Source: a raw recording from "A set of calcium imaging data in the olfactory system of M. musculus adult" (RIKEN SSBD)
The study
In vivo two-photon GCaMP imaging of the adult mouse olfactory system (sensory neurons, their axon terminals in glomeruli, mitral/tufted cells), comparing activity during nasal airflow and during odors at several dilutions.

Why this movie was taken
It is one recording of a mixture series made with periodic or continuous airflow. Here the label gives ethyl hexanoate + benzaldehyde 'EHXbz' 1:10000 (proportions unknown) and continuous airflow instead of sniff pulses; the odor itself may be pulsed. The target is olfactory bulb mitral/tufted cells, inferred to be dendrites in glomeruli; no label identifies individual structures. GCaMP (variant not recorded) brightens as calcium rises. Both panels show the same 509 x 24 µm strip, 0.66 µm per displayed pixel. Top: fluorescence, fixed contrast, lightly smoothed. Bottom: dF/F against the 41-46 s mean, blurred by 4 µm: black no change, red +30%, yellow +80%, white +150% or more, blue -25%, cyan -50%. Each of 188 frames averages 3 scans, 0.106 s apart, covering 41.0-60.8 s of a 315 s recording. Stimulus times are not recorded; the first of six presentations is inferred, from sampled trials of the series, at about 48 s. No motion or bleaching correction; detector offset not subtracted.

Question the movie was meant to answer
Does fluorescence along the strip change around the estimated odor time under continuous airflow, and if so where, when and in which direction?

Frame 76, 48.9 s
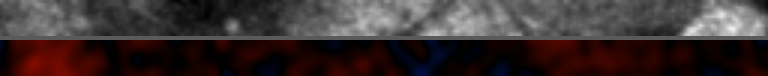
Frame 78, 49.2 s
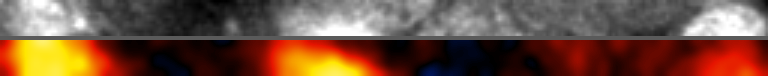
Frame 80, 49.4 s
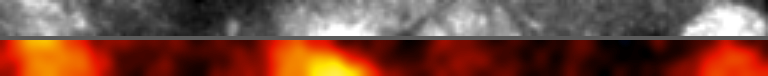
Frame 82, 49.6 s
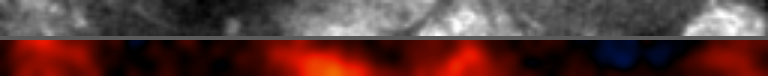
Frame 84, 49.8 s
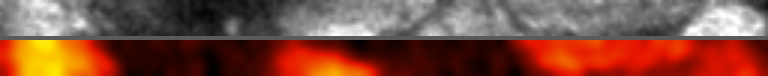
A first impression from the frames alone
Two fast surges about 0.75 s apart despite nominally continuous airflow. The frames show calcium rising at 48.9 s, falling by 49.7 s, then jumping within one frame at 49.8 s (first domain about 17 to 64%). Four separate domains re-rise almost together, which favours a shared cause. The earlier notes report the same interval in the other continuous recording and about 0.65 s with a 0.6 s artificial sniff. Before odor the first domain has no such rhythm. Inference: the pace may come from odor delivery, residual nasal pressure change, or a circuit excitation-inhibition cycle. That there are only two cycles suggests a short odor pulse or rapid adaptation.

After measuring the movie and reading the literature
Smell response comes twice under supposedly steady airflow
With air supposedly flowing steadily through a mouse's nose, one smell presentation made four regions of its smell centre light up twice about three-quarters of a second apart, in both steady-flow recordings examined; whether the smell arrived in two bouts or the brain made two bursts is untested.

What decides the cause could not be tested: there is no odor, flow or pressure trace, no sensory-terminal movie, and only the first of six presentations is in the file. What follows separates what is seen from what is inferred.

Seen: under nominally continuous airflow, 4 of 5 domains of the mitral/tufted strip brighten twice, with half-rises near 49.0 and 49.75 s. The first domain climbs to 182%, falls to 39%, then jumps to 148% in one frame. The interval is 0.715-0.74 s. Movement is negligible and no frames repeat, and averaging three scans or blurring could not make two rises seven frames apart. The fifth domain responds late and essentially once. A dim control strip also rises weakly twice, so the signal is not perfectly confined.

It repeats. The other continuous movie gives 0.695-0.75 s in the same four domains although its response starts 0.21 s earlier. Both periodic movies also give two surges, 0.635-0.675 s apart, on a clear 1.67 Hz sniff rhythm. The difference between modes is about one frame, with two movies each. In the main movie no 1.33 Hz rhythm precedes odor, and one of 1.5-2.25% would have been detected in the four domains. The other continuous movie is less clean: one domain is marginal there and another shows a 0.95 Hz component.

Inferred: three domains in two continuous movies (6 of 6) have a second surge 0.81-0.98 of the first and no comparable third. The order of domains is kept. This looks like an input presented twice, perhaps an odor episode about two sniffs long. In rats, odor under continuous flow reportedly gives only a tonic bulbar response (PMC3398873), and mouse mitral/tufted cells follow odor pulses (PMC9145232). I favour a structured odor or flow stimulus, about 55%.

Against this, the neuropil beside the brightest glomerulus has a larger second surge in both continuous movies (2.35 and 1.68 times) and a smaller one in both periodic movies (0.88, 0.57). The near-zero fitted drive between surges cannot tell missing input from inhibition, because these are bulb output cells. A bulb-generated cycle (about 25%) and onset-plus-offset responses (about 17%) therefore remain open.

The first reader's observation stands; a fixed circuit pace is possible but not required. The source paper's Methods, the five later presentations, or sensory-terminal recordings would settle most of it. Until then this is a reproducible, probably delivery-shaped response of modest interest.

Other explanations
1. Odor-gated excitation/inhibition cycle in bulb or bulb-cortex loop: about 25%. FOR: nearly the same interval in 2 of 2 continuous movies although onset differs by 0.21 s; D4 gain pattern; D1 undershoots (to -13 and -23%) while D4 re-rises (33 and 50%) around 50.6-51 s. AGAINST: near-equal second surge with no clear third in D1, D2, D5. Needs steady-stimulus proof and terminal imaging: cannot be run.
2. Onset plus offset responses, or valve pressure transients at switching: about 17%. FOR: D4 favours the second event; mitral/tufted cells preferring concentration decrements are known (PMC6397952). AGAINST: D1, D2, D5 respond almost equally and in the same order both times. Needs a different pulse length: cannot be run.
3. Breathing-linked pressure or leftover pulsing: about 2%. In the main movie no 1.33 or 1.67 Hz rhythm in fluorescence or motion, while the test finds 1.67 Hz in both periodic movies (R2 0.67-0.93 in D1, D2, D4, D5). AGAINST my rejection: in BZehx Con, D5 is marginal at 1.33 Hz (R2 0.09, level 0.08) and D4 has a 0.95 Hz component (R2 0.26, level 0.17); a pulse too weak to see without odor could still gate odor.
4. Imaging or processing artefact: under 1%.

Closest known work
Nearest: PMC3398873 (opened in passages). Rat voltage-sensitive dye imaging with simulated sniffs and continuous flow; 0 Hz flow evokes only a tonic odor response. Same: odor under continuous nasal flow, bulb imaging. Differs: rat, wide-field dye; no two surges in passages read. Left as new: two surges about 0.74 s apart in mouse mitral/tufted calcium under a 'continuous' label, 2 of 2 movies, possibly only a delivery feature.
PMC3027679 (opened): rat LFP; continuous deodorized flow induces no slow rhythm. Same: no baseline rhythm in the main movie. Differs: continuous test without odor.
PMC9145232 (opened): mouse mitral/tufted cells encode odor-pulse frequencies. Same: two puffs would give two surges. Differs: breathing mice, electrophysiology.
PMC6397952 (opened): subset responds to concentration increments or decrements; supports the offset rival. Differs: sniffing mice.
PMC13330860 (opened): human bulb theta reset by a sniff; a lead for the circuit rival, faster band.
PMC7378796 (opened): sniff-locked mitral/tufted GCaMP signals; cites Iwata 2017.

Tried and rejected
Motion, splice or saturation artefact: rejected. Motion registration fails during surges in the periodic movies (spurious 100+ px); those values were not used. Hidden baseline rhythm near 1.33 Hz in the main movie: not found, with injected-signal detection limits and a 1.67 Hz positive control; not fully clean in the other continuous movie. A third cycle at 50.6 s: not shared, D4 rises slowly while D1 undershoots. Leftover 0.6 s sniff generator: no 1.67 Hz signal in the main movie, and the interval is about one frame longer than in periodic. Opening a further movie failed.

